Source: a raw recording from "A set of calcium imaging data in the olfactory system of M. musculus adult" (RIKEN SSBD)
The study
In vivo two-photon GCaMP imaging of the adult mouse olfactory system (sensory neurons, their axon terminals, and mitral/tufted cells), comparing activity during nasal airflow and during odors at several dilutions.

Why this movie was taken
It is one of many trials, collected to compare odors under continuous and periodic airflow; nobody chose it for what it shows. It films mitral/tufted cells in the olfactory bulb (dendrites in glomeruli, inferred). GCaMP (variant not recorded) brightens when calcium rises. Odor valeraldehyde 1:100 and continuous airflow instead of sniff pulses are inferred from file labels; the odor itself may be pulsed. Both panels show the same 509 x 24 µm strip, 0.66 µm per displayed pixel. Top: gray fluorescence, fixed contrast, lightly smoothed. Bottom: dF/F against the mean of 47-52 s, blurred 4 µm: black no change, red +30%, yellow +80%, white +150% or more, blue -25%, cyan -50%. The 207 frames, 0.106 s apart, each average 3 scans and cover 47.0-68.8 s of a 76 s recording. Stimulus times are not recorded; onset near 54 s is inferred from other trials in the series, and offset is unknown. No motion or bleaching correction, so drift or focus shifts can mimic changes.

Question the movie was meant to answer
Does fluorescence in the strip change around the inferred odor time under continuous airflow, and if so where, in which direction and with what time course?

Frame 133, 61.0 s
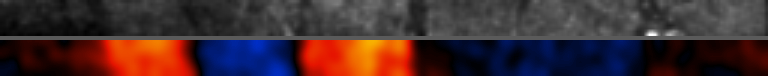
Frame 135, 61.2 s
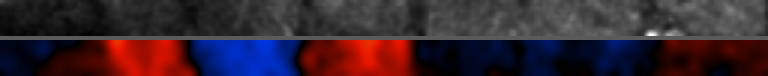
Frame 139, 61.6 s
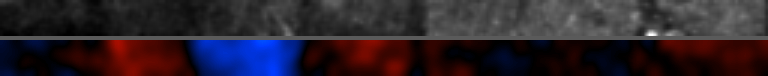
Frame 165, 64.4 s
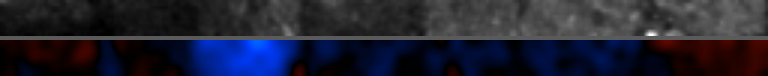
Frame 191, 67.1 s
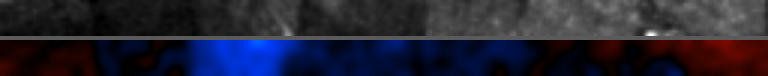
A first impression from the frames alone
Sharp-bordered suppression outlasts the excitation that preceded it and barely recovers. Seen: calcium falls below rest at 60.9 s, reaches about -24% by 61.9 s and is still -18 to -20% at 68.8 s, while both strong neighbours return near rest by about 62.5 s without a comparable undershoot. Inference: simple afterhyperpolarization or indicator kinetics fit a hold this long poorly. Lost tonic sensory input or lasting glomerular or granule-cell inhibition are candidates. Another candidate is that closing the odor valve leaves steady airflow slightly changed: this tuft follows odor-free airflow in periodic trials, so a flow step could hold it low without any neural memory of the odor.

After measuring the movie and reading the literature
One glomerulus stays dim after odor ends
In one imaged strip of mouse olfactory bulb, a single glomerulus excited by valeraldehyde became dimmer than before the odor in 4 of 4 valeraldehyde trials and stayed dim to the end of the clip, about eight seconds, whereas after benzaldehyde (2 of 2 trials) it dipped little and soon returned.

The claims that decide the cause could not be tested: there are no blank valve pulses, flow records, glutamate images or drugs, and the excerpt stops before recovery. One test went against the observation. The tuft was already dimming at 2.1-2.5% per second before odor in both continuous valeraldehyde trials, and a straight-line extension of that drift would account for its late level. The extension also makes benzaldehyde trials rise by 21-36%, so it is probably wrong, and the periodic trials, with no drift, still dip.

What is seen is clear. After valeraldehyde, the tuft with slanting processes falls below its pre-odor brightness in 4 of 4 trials (25-42% at 62-64 s), two with continuous and two with periodic airflow. At the end of the clip it is still 13-37% low. In the main movie it crosses zero about frame 132 and recovers at 1.75% per second, so 'barely recovers' is slightly strong; periodic trials recover a third to a half. On the display scale the drop is 21%; the true size depends on detector offset. Tissue moves under a pixel and the tuft keeps its pattern, while another tuft brightens. Averaging three scans cannot make a change lasting seconds.

The second odor is the informative control. Benzaldehyde excites the tuft just as much, yet leaves a lasting dip in 0 of 2 trials. In the closest pair the excitation is 0.611 and 0.628 and the dip -0.081 and -0.005. Another tuft, hardly excited on average, stays about half dimmed after benzaldehyde in 2 of 2 trials. This speaks against intrinsic afterhyperpolarization and indicator kinetics, as the reader suspected, and against one common airflow step. Airflow-locked signal also continues in the dimmed tuft at 0.88-0.89 of its size (2 of 2 periodic trials). Not excluded are a flow error peculiar to one odor line, benzaldehyde residue hiding a dip, and session order, because benzaldehyde files come first.

The contrast with strong neighbours is weaker than described: their resting signal is low, and they too sink by 7-15% in the continuous trials. Their stronger drive by valeraldehyde (about 4-6 fold) keeps lateral inhibition possible.

The likeliest reading is odor-specific loss of resting drive, perhaps at the input: in the nearest paper opened, PMC8059884, suppressed calcium nearly always came with suppressed glutamate. Suppression and off-responses are known there and in PMC4219419. New here is only the length and the contrast between odors, in one field, six trials. The source paper was not found and may plot these traces.

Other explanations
1) Airflow or valve step (about 8%). For: g3 follows odor-free airflow. Against: different tufts dim after different odors (g3 4/4 valeraldehyde, g1 2/2 benzaldehyde); airflow-locked amplitude in g7 is 1.07-1.12 after odor. Not excluded: a flow error peculiar to one odor line. No blanks.
2) Lateral inhibition (about 30%). For: flanking tufts g2 and g4 are driven about 4-6x more by valeraldehyde than by benzaldehyde, in step with the dip. Against: they return near rest by about 62.5 s, so inhibition must outlast its drive; g1 dims after benzaldehyde when its neighbour g2 is weakly driven.
3) Intrinsic afterhyperpolarization or indicator undershoot (about 7%). Against: matched-excitation pairs above. Weak comparison: g2 and g4, which have low baselines.
4) Residual benzaldehyde hiding a dip in g3: not excluded; g4 stays +17 to +19% at 65-69 s.
5) Session order: by file number the benzaldehyde trials come first, so odor and order are confounded; g1 dimming only in the earlier trials argues against simple run-down, as does g3 starting trials 44 and 45 at similar levels (0.213, 0.201).
6) Slow drift of g3 under continuous flow (about 10% for the late hold): see observation; does not explain the periodic trials.
7) Motion, focus, bleaching, display (about 3%): checks.

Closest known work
Nearest opened: PMC8059884 (passages). Same: M/T glomeruli suppressed below baseline in an odor- and glomerulus-specific way; pure suppressive (7.2%) and biphasic (3.5%) glutamate responses; suppressive calcium nearly always with suppressed glutamate, put down to OSN adaptation, receptor-level inhibition or less external tufted drive. Differs: suppression scored only to 0.5 s after offset; no continuous-flow condition in the passages read. Left as new: the length of the hold and two odors giving matched excitation but different aftermath in one glomerulus.
PMC8578712 (opened, passages): suppressive M/T calcium persists under GABA-B block; same 0.5 s limit.
PMC4219419 (opened, passages): mitral cells occasionally show off-responses; none in almost 1000 external tufted pairs.
PMC7335155, PMC3610170, PMC8127944, opened, passages: no matching post-odor hold found. PMC10957668: opened for source-paper words, no match.
Patterson et al. 2013 is cited in PMC8059884; a post-odor afterimage there is recalled, and a search for it did not return it.

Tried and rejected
Drift and focus, border artefact, detector-offset sensitivity: none explains the dip. Loss of airflow: signal still present. Own-excitation prediction across trials: fails. A purely subtractive loss is not claimed: amplitude 0.88-0.89, mean 0.81-0.85 (up to 0.90 with an offset), so proportional loss is equally possible. The decline of peaks and troughs during odor is not specific: it occurs with benzaldehyde too. Straight-line drift test came out against the late hold in 2 of 2 continuous trials and is reported. g1 of trial 42 failed in a check (empty region), redone in checks. Averaging of 3 scans (0.3 s over 3 frames at most) cannot create a hold of seconds; the excerpt ends at 68.8 s, so the end of the dip is unseen; the single plane leaves depth unsampled.

